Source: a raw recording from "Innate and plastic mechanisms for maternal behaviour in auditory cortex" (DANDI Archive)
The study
Mouse pups away from the nest emit ultrasonic distress calls, and virgin females can learn to retrieve them while co-housed with a mother and litter. The authors imaged calcium in excitatory or inhibitory neurons of the auditory cortex of female mice while playing pure tones, recorded pup calls, or calls morphed to be faster or slower. They ask how much of the cortex's sensitivity to pup calls is innate, and how experience with pups and oxytocin shape it.

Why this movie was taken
It is one of many recordings across animals, cell types and sounds, not selected for what it shows, and may be uneventful. Mouse EV122 (C57BL/6) is a pup-experienced, co-housed virgin female; right auditory cortex, in vivo two-photon imaging. One grey panel shows a calcium indicator (type not recorded) in excitatory neurons; a cell brightens as calcium rises with firing. Pup calls with changed intervals between syllables were played, but sound times are not stored. The clip lasts 58.62 s (230 frames, about 0.26 s apart), an excerpt from raw frames 600-833 of 1220. A 5-frame running mean (1.3 s) and slight smoothing blur brief events; flickering grain is photon noise. Contrast is fixed; motion and bleaching are uncorrected. Scale is unknown; the picture may be rotated or mirrored.

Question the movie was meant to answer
Do excitatory neurons in the auditory cortex of an experienced female change their calcium signal while tempo-morphed pup calls are played, and if so which cells and when?

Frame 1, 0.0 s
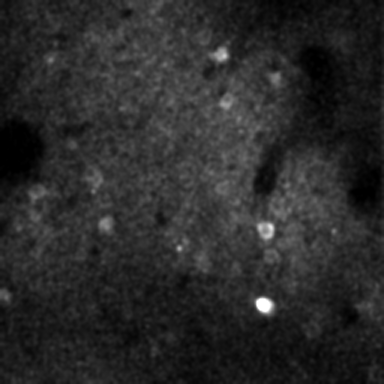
Excitatory neurons of the auditory cortex sit here in a mesh of dendrites and axons, and their calcium indicator turns spiking into light: action potentials open voltage-gated calcium channels, the cytosol fills with calcium within tens of milliseconds, and pumps and exchangers clear it over roughly a second. Sound reaches these cells through the thalamus and local recurrent circuits, with inhibition shaping which call rhythms drive them. In this co-housed female, experience may have widened or retuned that sensitivity, and calls with altered intervals between syllables test it.

At the start most neurons look quiet, their somata barely rising above the diffuse neuropil glow. A few stand out; one below the narrow vessel shows a bright cytoplasmic ring around a dimmer nucleus, the usual pattern when indicator stays out of the nucleus, and a fainter ringed cell lies beside it. Farther along, one soma is filled and saturated. It could be firing strongly, but heavy expression with indicator in the nucleus, as in some compromised cells, would look the same; only a later change can separate these. The dark gaps are probably blood vessels, which hold no indicator and shadow tissue beneath them. One frame gives baseline brightness, not responses.

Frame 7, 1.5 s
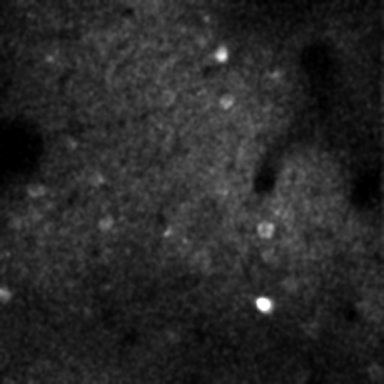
The ringed neuron below the narrow vessel is losing its indicator signal, probably as part of a wider fall in cortical activity. Its ring brightens to about 0.5-0.8 s, then loses roughly half its signal by 1.5 s. That pace fits calcium being pumped out after a burst of spikes, stretched by the running mean. A soma near the large upper vessel and one in the left-hand group fade over the same second, and the fainter cell beside the ring dims slightly. The neuropil, which pools calcium from countless dendrites and axons, falls with them, from about 12% above its later quiet level at the start to 4% at 1.5 s. The clip therefore probably opens on the tail of a shared burst.

Meanwhile the bright soma at the top becomes more compact and ends brighter than it began, the cell below it changes from a ring to a fuller disc, and some puncta, probably dendrite or axon cross-sections, fade while one nearby persists. These changes of outline suggest that the brain also moved slightly in depth.

The saturated soma stays clipped, so its activity remains unreadable. Without sound times, the shared fall cannot be tied to a call.

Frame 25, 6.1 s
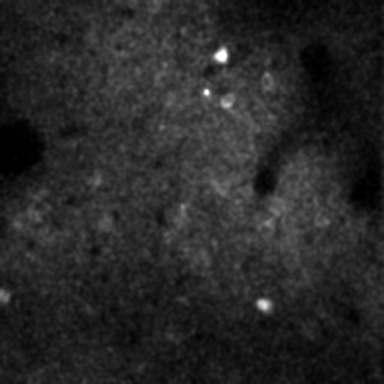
Several excitatory neurons share a second, smaller calcium rise near 3 s and then quieten. The ringed neuron below the narrow vessel recovers by about 3.1 s, together with the soma near the upper vessel, the top soma and a left-hand cell, and the neuropil lifts by only a few percent. Brief common input is plausible. The ringed neuron then fades stepwise until its outline is essentially gone at 6.1 s, as calcium extrusion would produce.

A depth shift probably contributes, because a thin elongated ring takes the place of the filled soma near the upper vessel. The lower soma drops out of saturation by about 5.2 s while the top one reaches its brightest near 5.4 s. Opposite changes fit tissue tilt, or simply two cells with different activity.

A compact punctum beside the second upper cell emerges by 5.4 s and is intense at 6.1 s, perhaps a local calcium rise in a dendrite, or a neurite or soma cap entering focus. Falling calcium and slight defocus can each explain the ringed cell's fade, and this recording cannot fully separate them.

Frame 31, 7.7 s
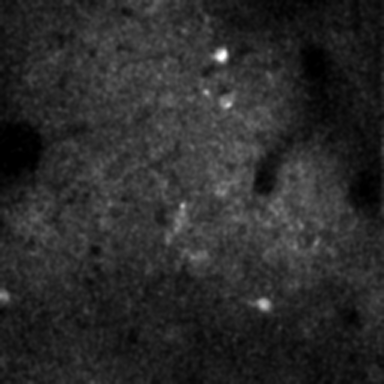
The excitatory neurons first change by ones and twos, then a broad calcium rise begins in the last half second. The punctum beside the second upper cell stays intense until about 6.7 s, then fades over roughly a second to a faint spot. Calcium extrusion could produce that decay, but the elongated ringed cell near the upper vessel vanishes in the same interval, which leaves room for both to have left focus.

Other structures come in. The lower soma dims further yet gains a short process on one side, probably a proximal dendrite or the axon entering the plane; a calcium change alone would not readily add this new outline. In mid-field, a beaded, elongated streak strengthens gradually, perhaps a dendrite or grazed soma, and a faint ringed cell appears below the narrow vessel, off to the side.

The second upper cell brightens along one edge, which is ambiguous. The neuropil is steady to about 7.1 s, then climbs by nearly 10% by 7.7 s. Such a rise across many dendrites and axons at once is hard to explain by a few cells changing focus, so the local network is probably becoming active, for reasons the recording does not give.

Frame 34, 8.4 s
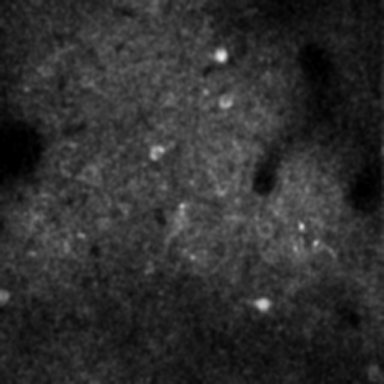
The local cortical network now takes in calcium together, the first clear population event in the clip. The neuropil rises in every quarter of the field, from about 13% above its quiet level at 7.7 s to 26% at 8.4 s. Neuropil signal pools calcium from many dendrites, axons and synaptic compartments, and can be coherent over at least 200 µm (PMC5519560). Vessel interiors stay dark and the shadows keep their pattern, so neither brighter illumination nor a large depth shift explains it.

A previously unseen mid-field neuron lights up with this rise. It emerges at 7.9 s and brightens steadily to 8.4 s as a cytoplasmic ring around a dim nucleus, with a short process probably marking a proximal dendrite. The running mean would turn an abrupt burst into this ramp, so firing is the leading explanation.

A faint, triangular, pyramidal-like soma and other outlines appear near the large left-hand vessel, while puncta and a curved neurite appear below the narrow vessel. They probably share the same activity. Slight motion could add to it, because the second upper cell changes from a one-sided patch to a ring and the streak's lower end thins. Pup calls, other auditory input, or a change in arousal could drive such an event; sound times are missing.

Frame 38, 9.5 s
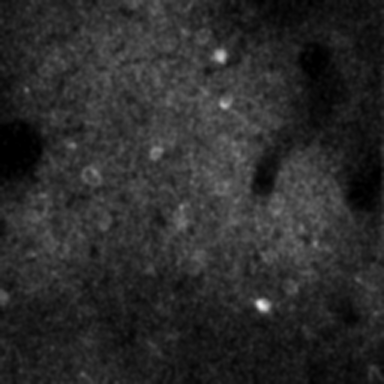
The network event is subsiding, and calcium is being cleared from neuropil and cell bodies at similar speeds. The neuropil falls from 26% above its quiet level at 8.4 s to 15% at 9.5 s. The mid-field neuron peaks near 8.7 s and has lost about 40% by 9.5 s, a pace that fits pumps and exchangers working after spiking stops. Its dendrite-like process disappears and its ring becomes a small, blurred disc. A thin process can sink below the noise as calcium falls, although slight defocus could contribute.

The pyramidal-like soma near the large left-hand vessel follows a different course: its triangular outline rounds into a clear ring by 9.0 s and holds, perhaps because its calcium rose later, or because the plane moved from the bases of its dendrites into the cell body.

Meanwhile the puncta and curved neurite below the narrow vessel fade, as neurites in the same event would. Faint ringed cells emerge beside the top and lower somata. The lower soma brightens as it loses its process, and the second upper cell becomes one-sided again, so some motion probably remains. The shared fall supports a real population event, but its trigger is unknown.

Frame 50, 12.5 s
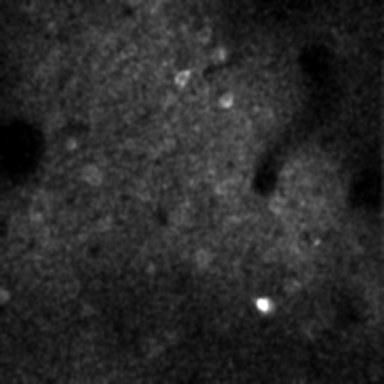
A previously invisible excitatory neuron near the top and second upper cells has probably just fired. It is absent at 12.0 s but a bright cytoplasmic ring at 12.5 s, with a pointed corner suggesting a dendrite base. The second upper cell and the top soma barely change in that half second, so local calcium entry explains its appearance better than a depth shift. A small shift remains possible, because two puncta dim together.

The neuropil is still settling: it makes a shallow second crest about 14% above its quiet level near 11.8 s and is falling by 12.5 s. This neuron rises as the surrounding network declines, so its burst looks like its own. A punctum beside the large left-hand vessel peaks at 11.5 s, closer to the shared crest.

Slow movement probably accounts for some other changes. A thin capillary-like shadow disappears and another beneath the top soma lengthens; these hold no indicator, so spiking cannot change them. The top soma fades, and the left-hand ring blurs into a disc. The mid-field neuron keeps fading while retaining a faint ring, as expected when calcium clears from a cell still in focus.

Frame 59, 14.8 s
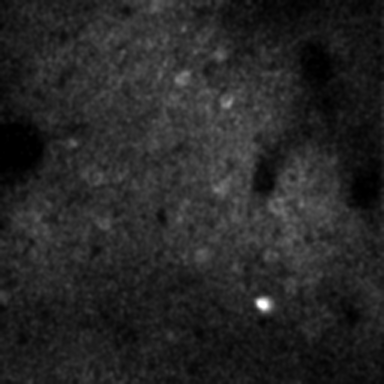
The neuron that appeared beside the two upper cells completes what looks like a calcium transient, the strongest sign of firing so far. Its soma climbs to a peak near 13.3 s, about as fast as the running mean would render an abrupt burst, and then fades over roughly 1.5 s, as expected when pumps and exchangers clear calcium and the indicator releases it. A thin process from its pointed corner, probably a dendrite, shows most clearly around the peak and fades with the soma. The cell keeps its place and rough outline, and the second upper cell remains a ring of similar brightness, so defocus alone is a poor explanation.

Slow depth movement still contributes: the left-hand ring fades, the capillary-like shadow shortens by 14.8 s, and the fired cell's nucleus becomes less distinct. A punctum beyond the narrow vessel comes and goes between 13.3 and 14.8 s, by either cause. With no shared rise in neuropil and no sound times, this one cell's burst could be spontaneous or call-driven.

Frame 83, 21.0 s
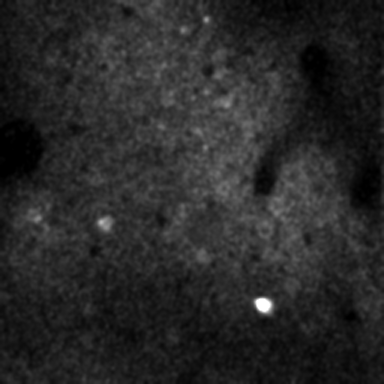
A second excitatory neuron, beyond the large left-hand vessel, has probably begun to fire. Its soma is a faint disc through 20.0 s but bright by 21.0 s, in the same place and at about the same size, a speed that fits spike-driven calcium entry. However, the top soma fades slightly in that same second, puncta emerge above it and the capillary-like shadow beneath it shrinks to a round spot, so a depth shift could contribute; whether the cell now fades in place will help decide.

The previously fired neuron has almost sunk into the neuropil by 15.9 s, completing its transient. In mid-field, the streak beside a small vessel reappears with a bright punctum at its lower end. The punctum dims by 17.9 s while the streak lingers, so a local calcium rise in a dendrite is possible, as is slight motion.

The lower soma dips near 17 s as the tissue shifts briefly sideways, then swells in its clipped area and briefly shows a process near 18.9 s, which again suggests motion. The neuropil stays flat from about 15 to 20 s, then lifts by about 8% by 21.0 s. The new neuron may therefore be an early member of a wider event, although no call can be assigned.

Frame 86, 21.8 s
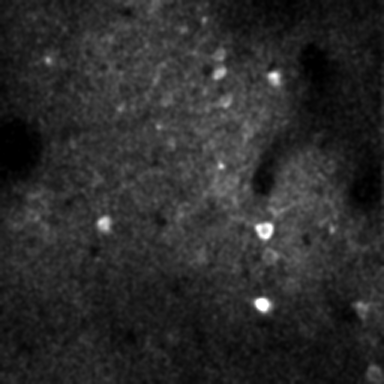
Many scattered excitatory neurons now brighten together with the neuropil, the strongest evidence so far of shared cortical firing. At 21.8 s, ten of the fifteen most changeable cell bodies are rising at once, where independent timing would rarely give more than five. The ringed neuron below the narrow vessel shows it best. Its faint ring was already in focus at 21.0 s, then climbs at every step to saturation by 21.8 s while its outline and dim nucleus stay put. Spike-driven calcium entry explains that better than a depth shift, and the running mean would turn a sudden burst into such a ramp. Thin processes, probably dendrites, sharpen beside it.

In the same 0.8 s, a soma beside the upper vessel lights up, as do two cells by the capillary-like spot and, more weakly, cells toward the field edge. The neuropil climbs from about 7% to 13% above its quiet level, as expected if many unseen dendrites and axons join in. The spot and large vessels barely change, though dimming upper puncta leave room for slight motion.

In awake rat auditory cortex, sounds typically drive strong firing in fewer than 5% of neurons at any instant (PMC2214813), so a scattered minority could still be a sound response. Recurrent or arousal-linked drive is equally possible without sound times.

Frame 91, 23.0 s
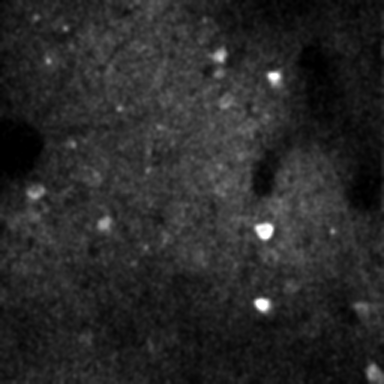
The shared event unfolds as a staggered set of calcium transients. The neuron beyond the left-hand vessel peaks first, near 21.5 s, then the lower of the two cells by the capillary-like spot at 22.0 s, the ringed neuron below the narrow vessel near 22.3 s, the soma beside the upper vessel near 22.5 s, and finally the top soma, a far left-hand cell and the far-corner cell near 22.8 s. Neurons recruited or sustained differently by a common input would peak in this way; the running mean and indicator kinetics blur the exact order.

The ringed neuron's cytoplasm and nucleus merge into a saturated soma by 22.3 s, which stays in place and bright to 23.0 s. Sustained or repeated spiking could hold calcium up, but clipping, slow indicator release and the running mean could also produce this plateau. The neuron beyond the left-hand vessel dims gradually without losing its outline, as calcium clearance predicts, strengthening the case that it fired.

The neuropil crests at about 13% above its quiet level near 22.0 s and halves by 23.0 s, and the dendrite-like processes and mid-field punctum fade with it. The left-hand ring and upper puncta emerge late. Slight depth motion may help exchange them, but it need not explain the main sequence.

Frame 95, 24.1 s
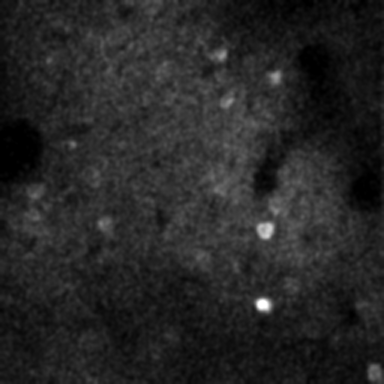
The ringed neuron below the narrow vessel is now probably clearing the calcium it took in around 21-22 s. Its saturated soma dims step by step from 23.0 to 24.1 s, and the dim nucleus reappears inside a cytoplasmic ring that keeps its place and size. Pumps and exchangers removing calcium after spiking stops would produce this, slowed by the indicator and running mean. The soma beside the upper vessel, the top soma and the far left-hand cell fade over the same second, consistent with bursts ending at similar times, while the second upper cell holds and the lower soma stays clipped.

The neuropil returns almost to its quiet level, from about 7% above it to 1%, so the whole event is ending rather than a single cell leaving focus.

Some depth motion still runs underneath. Upper puncta, the left-hand ring and the lower cell by the capillary-like spot fade, a small soma emerges just above the ringed neuron, and the narrow vessel's shadow lengthens as dark slits appear elsewhere. Spiking cannot move those shadows, so a little of the shared dimming may be defocus.

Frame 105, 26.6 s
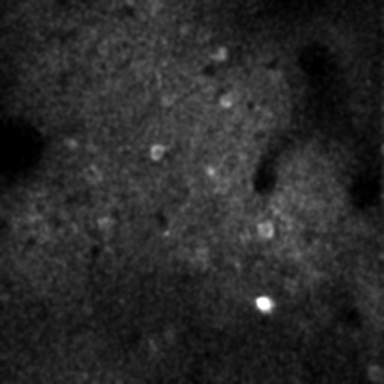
The cortex first finishes one calcium event and then starts another. The ringed neuron below the narrow vessel keeps clearing calcium until about 25.9 s, returning to a pale ring around a dim nucleus in the same place. This slow tail, still in outline, supports spiking that stopped earlier, with continued extrusion and slow indicator release. The soma beside the upper vessel fades away over a similar period, but leaves no ring behind, so it may also have left focus.

The tissue shifts briefly sideways, most near 25.7 s; the lower soma dims with the shift and recovers after it, and dark capillary-like spots open near the upper somata. Mice make small twitches, both spontaneously and after tones (PMC13326863), so a body movement is one possible cause.

A wider rise follows. The mid-field neuron seen near 8 s reappears at the same place and brightens through 26.6 s with its ring and pointed process stable, the ringed neuron nearly doubles from its low point, and a punctum lights up nearby. The neuropil climbs from its quiet level at 25 s to about 9% above it at 26.6 s. New calcium entry across the network is the likelier reading, with motion adding to it; the trigger is unknown.

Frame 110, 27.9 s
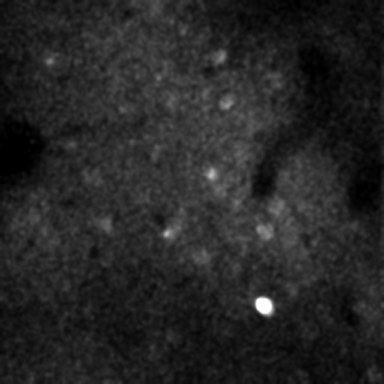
A second, smaller shared calcium event crests and ends here. The mid-field neuron peaks near 26.6 s and its ring and pointed process fade to a trace by about 27.9 s, losing half their signal in roughly 0.8 s. The ringed neuron below the narrow vessel peaks near 27.1 s, more than twice its low point a second earlier, and then falls back as its ring blurs. The top soma brightens and dims with it. The neuropil does the same, from about 9% above its quiet level at 26.6-26.9 s to none at 27.9 s. Such a common rise and fall fits brief shared firing followed by calcium extrusion; nearby cells cleared calcium this quickly after the event near 22 s.

The mid-field punctum brightens in place until about 27.6 s, then eases, which suggests calcium entry into a dendrite or grazed soma. The punctum beside the small vessel brightens and regains its streak.

The brain probably also settles after its recent shift: the lower soma refills its clipped area, the small capillary-like spot beside the second upper cell closes, and a faint soma emerges above the ringed neuron. Spiking cannot close the spot, so motion contributes, but the field-wide change is harder to explain that way. No call can be assigned.

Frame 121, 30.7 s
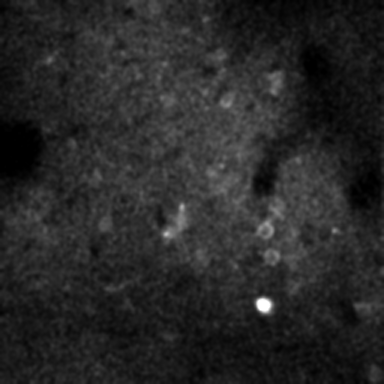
Several excitatory neurons begin to brighten together at the end of this interval, after a short pause, probably because they have started to fire again. The ringed neuron below the narrow vessel first fades from a pale disc to a faint ring by 29.2 s, then to small fragments, through calcium clearance, drift or both. Between 30.2 and 30.7 s it returns as a crisp cytoplasmic ring around a dim nucleus, while a second ringed cell appears between it and the lower soma, and the soma beside the upper vessel brightens. All three start within about 0.2 s of one another. The dark vascular pattern had already matched earlier frames from about 29 s, while these cells were still dim, so a return to a familiar depth does not by itself account for their rise. A thin curved neurite sharpens far from these cells, and slight refocusing remains possible.

The mid-field punctum dims gradually, by calcium clearance or drift. The streak beside the small vessel gains a bright tip at 29.7 s and holds its branched outline, which looks like a neurite or grazed soma in focus, perhaps with calcium raised. The neuropil lifts by only a few percent by 30.7 s, so the event is just starting.

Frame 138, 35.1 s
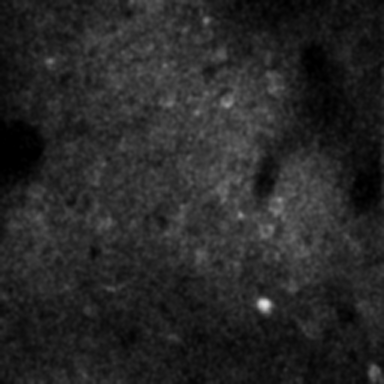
Two neighbouring excitatory neurons below the narrow vessel probably fire together near 31 s, then clear their calcium. Both cytoplasmic rings were already in focus at 30.7 s; they brighten sharply by 31.5 s without changing place or size, while the soma beside the upper vessel, the far-corner cell and an upper-field punctum also rise. The neuropil crests with them at about 6% above its quiet level near 31.2 s and is back by 32.5 s. Shared auditory or recurrent drive, recruiting several of the cells active near 22 s, is therefore plausible.

The upper ringed neuron then fades, holds a plateau near 33-34 s and is still a faint ring at 35.1 s, as expected from calcium extrusion, slow indicator release and perhaps further spikes. Its partner drops faster, briefly regains a complete ring at 33.5 s, then nearly vanishes. Depth drift probably contributes: the branched streak disappears, a ringed soma resolves just below the vessel's end, and the curved neurite sharpens and fades.

The lower soma, which had been fading since about 28 s, drops out of saturation by 34.6 s. Steady drift or a slow fall in its calcium could explain this. A small neuropil lift of about 3% near 34.8 s is too weak to interpret, and no event can be tied to a call.

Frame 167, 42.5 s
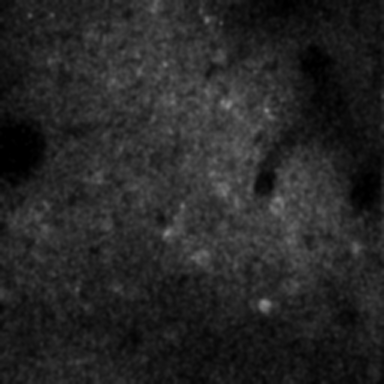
The excitatory neurons enter a quieter stretch, with no group brightening like those near 22 and 31 s. Below the narrow vessel, the upper ringed neuron loses its remaining outline by 36.3 s. Calcium extrusion could finish its transient this way, although drift may have hastened it. The ringed soma at the vessel's end stays recognisable, so the plane has not moved far there.

The lower soma, already out of saturation, loses about half its remaining signal by 38.4 s and then levels off as a dim disc. Its whole decline has taken some ten seconds, too slow for clearance after one burst. Waning spiking is possible, but the brief return of its side process at 38.9 s favours defocus, as does the gradual loss of contrast in the dark vascular pattern since about 30 s. The far-corner cell also fades, while the curved neurite strengthens until 39.9 s and then disappears.

By 42.5 s the streak beside the small vessel returns with a bright lower end, again probably a neurite or grazed soma regaining focus, though local calcium entry could add to it. The neuropil stays within about 3% of its quiet level, giving no evident population response.

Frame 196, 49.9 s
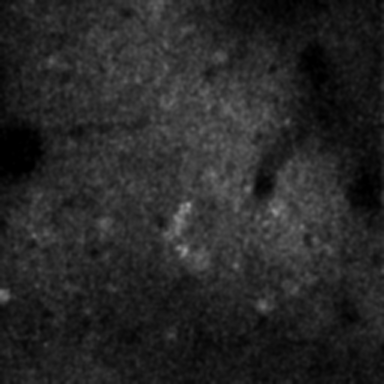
Excitatory neuron cell bodies stay mostly quiet here, and the liveliest signals come from small structures, probably neurites. One compact punctum beside the second upper cell is intense at 45.1 and 46.1 s and faint by 47.4 s. It lies exactly where a punctum flared near 6.4 s, so one fixed neurite probably lit up twice. A second, beside the upper vessel, is bright at 47.4 and 48.6 s and reduced to a trace at 49.9 s. Local calcium entry into a dendrite or axon could do this, as could neurites crossing the plane; the running mean stretches even a brief flash to about 1.3 s. The tissue shifts sideways between about 46.5 and 48.5 s, which weakens the case for the second.

The streak beside the small vessel fades after 45.1 s, then returns by 49.9 s broader and beaded, with a separate bright spot beyond its lower end. Such rapid brightening fits calcium entry, but the changed outline favours a different slice of the neurite or grazed soma. The ringed soma at the narrow vessel's end briefly gains a process at 46.1 s and the lower soma dims further, both consistent with drift. The neuropil drifts up by only a percent or two, giving no sign of a population response.

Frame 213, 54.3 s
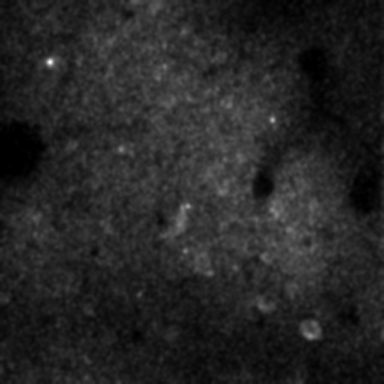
The branched streak beside the small vessel and the spot beyond its lower end may share a calcium rise, as parts of one neurite would if spikes spread through it. Its upper tip and the spot brighten together by 50.7 s, peak near 51.5 s, then fade over about three seconds. The neuropil makes a small crest, about 6% above its quiet level, near 52 s and falls back by 53.5 s, so weak shared activity may accompany them. However, the spot becomes a doublet and the streak narrows and broadens again as the narrow vessel's shadow lengthens and shortens, so drift contributes and the link remains a guess.

A different set then appears. An upper-field punctum, at a site that also lit up near 22 and 31.5 s, is faint at 52.7 s and intense at 53.5 and 54.3 s, and another lights up near the narrow vessel. A ringed neuron deep below that vessel is absent at 53.5 s but crisp at 54.3 s. Spiking could fill it that fast. The tissue also moves sideways near 54 s, the disc-like soma nearby thins to a crescent and the capillary-like shadow beside the large left-hand vessel fades, so refocusing could instead have brought it in. Whether the ring fades in place will help decide.

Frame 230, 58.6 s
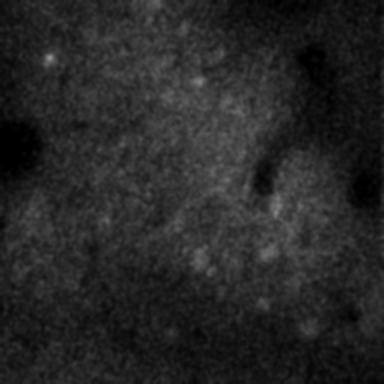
The ringed neuron deep below the narrow vessel probably fired and is now clearing its calcium. It is brightest near 55.0 s, loses half its signal in about 1.5 s, and is still a faint ring at 57.1 s and a pale disc by 58.6 s. This decay in place supports spiking, although the final blurring suggests drift too.

The upper-field punctum dims by 55.8 s, returns to a peak near 57.1 s, then splits into a doublet and fades. Two bursts of calcium in a neurite could do this, but the changing shape leaves movement through focus possible. The punctum near the narrow vessel is gone by 56.3 s, and the branched streak fades away as a capillary-like spot beside it closes and the vessel's shadow lengthens. From about 56.5 s the dark vascular pattern matches earlier frames least well, so the plane has probably moved farther here than at any earlier time, and losses in the last two seconds are poor evidence of falling calcium.

The neuropil shows no clear shared rise. The clip therefore ends with sparse firing in a few structures, unlike the field-wide events earlier, and none of it can be tied to a call.

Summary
Excitatory neurons of the auditory cortex take in calcium when they spike, then clear it with pumps and exchangers, so a soma that brightens and fades in place probably fired. Here single-cell firing was set against repeated network events, in which the neuropil, the pooled calcium of dendrites and axons, rose across the field. It rose to about 26% above its quiet level at 8.4 s, 13% at 22 s, 9% near 27 s and 6% near 31 s, and was already raised at the start.

The 22 s event was the clearest for cell bodies: ten of fifteen rose together, with peaks spread from 21.5 to 22.8 s, and most faded in place. The ringed neuron below the narrow vessel filled at 21.8-23.0 s, cleared by about 25.9 s, and rose again near 27 and 31 s. A mid-field neuron lit up near 8.7 and 26.6 s. Another, near the upper somata, fired apart from the group near 13.3 s. After 35 s cell bodies were mostly quiet and puncta, probably neurites, dominated, until a deep ringed neuron appeared at 54.3 s. Small sideways shifts and some depth motion altered outlines throughout, and slow depth drift mattered most after about 30 s and in the last two seconds.

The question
The movie answers this partly. Excitatory neurons did change their calcium signal, singly and together: the mid-field neuron (8-9 and 26-27 s), the cell near the upper somata (12.5-14.8 s), the ringed neuron with the upper-vessel soma, the cell beyond the left-hand vessel and others (21-24 s), the two ringed neighbours (from 31 s), and, less surely, the deep ringed cell (54.3-57.1 s). The 8.4 s frame shows the strongest network response and 21.8-23.0 s the strongest in cell bodies; 20.0 s and 42.5 s show quiet states. Whether calls caused any of this is not answered, because sound times are missing and the events are too few to show a rhythm. Two other recordings from this mouse, also with calls, have neuropil rises of up to about 16%, so such events are usual for her but have no silent control here. Nor can one recording show an effect of tempo or maternal experience.

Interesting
1. Scattered neurons and neuropil rose together near 22 and 31 s, with the ringed neuron and upper-vessel soma in both. They could share auditory, recurrent or arousal-linked input. Confidence that activity was shared is moderate to high, because vessel shadows stayed largely in place; confidence in any cause is low. Imaging aligned to sounds, with silent trials and face or body video, would test it.

2. The lower soma fell from saturation at 28 s to about a quarter of that signal by 38 s, and was almost gone by the end. Earlier dips at 17 and 25.7 s coincided with sideways shifts. Drift is my leading guess; waning spiking or recovery from high calcium is possible. A compromised cell with stably high indicator should not fade in place. Confidence is low; a depth stack before and after, with a second-channel marker, would separate these.

3. Puncta flared between 45 and 57 s while most somata stayed dim, and one lit up at exactly the same place near 6.4 and 45.7 s. They may be dendritic or axonal calcium events independent of local cell-body firing. Confidence is low, since some changed shape or appeared as the tissue moved. Faster, motion-corrected imaging of sparsely labelled neurons, following each neurite to its soma, would test it.

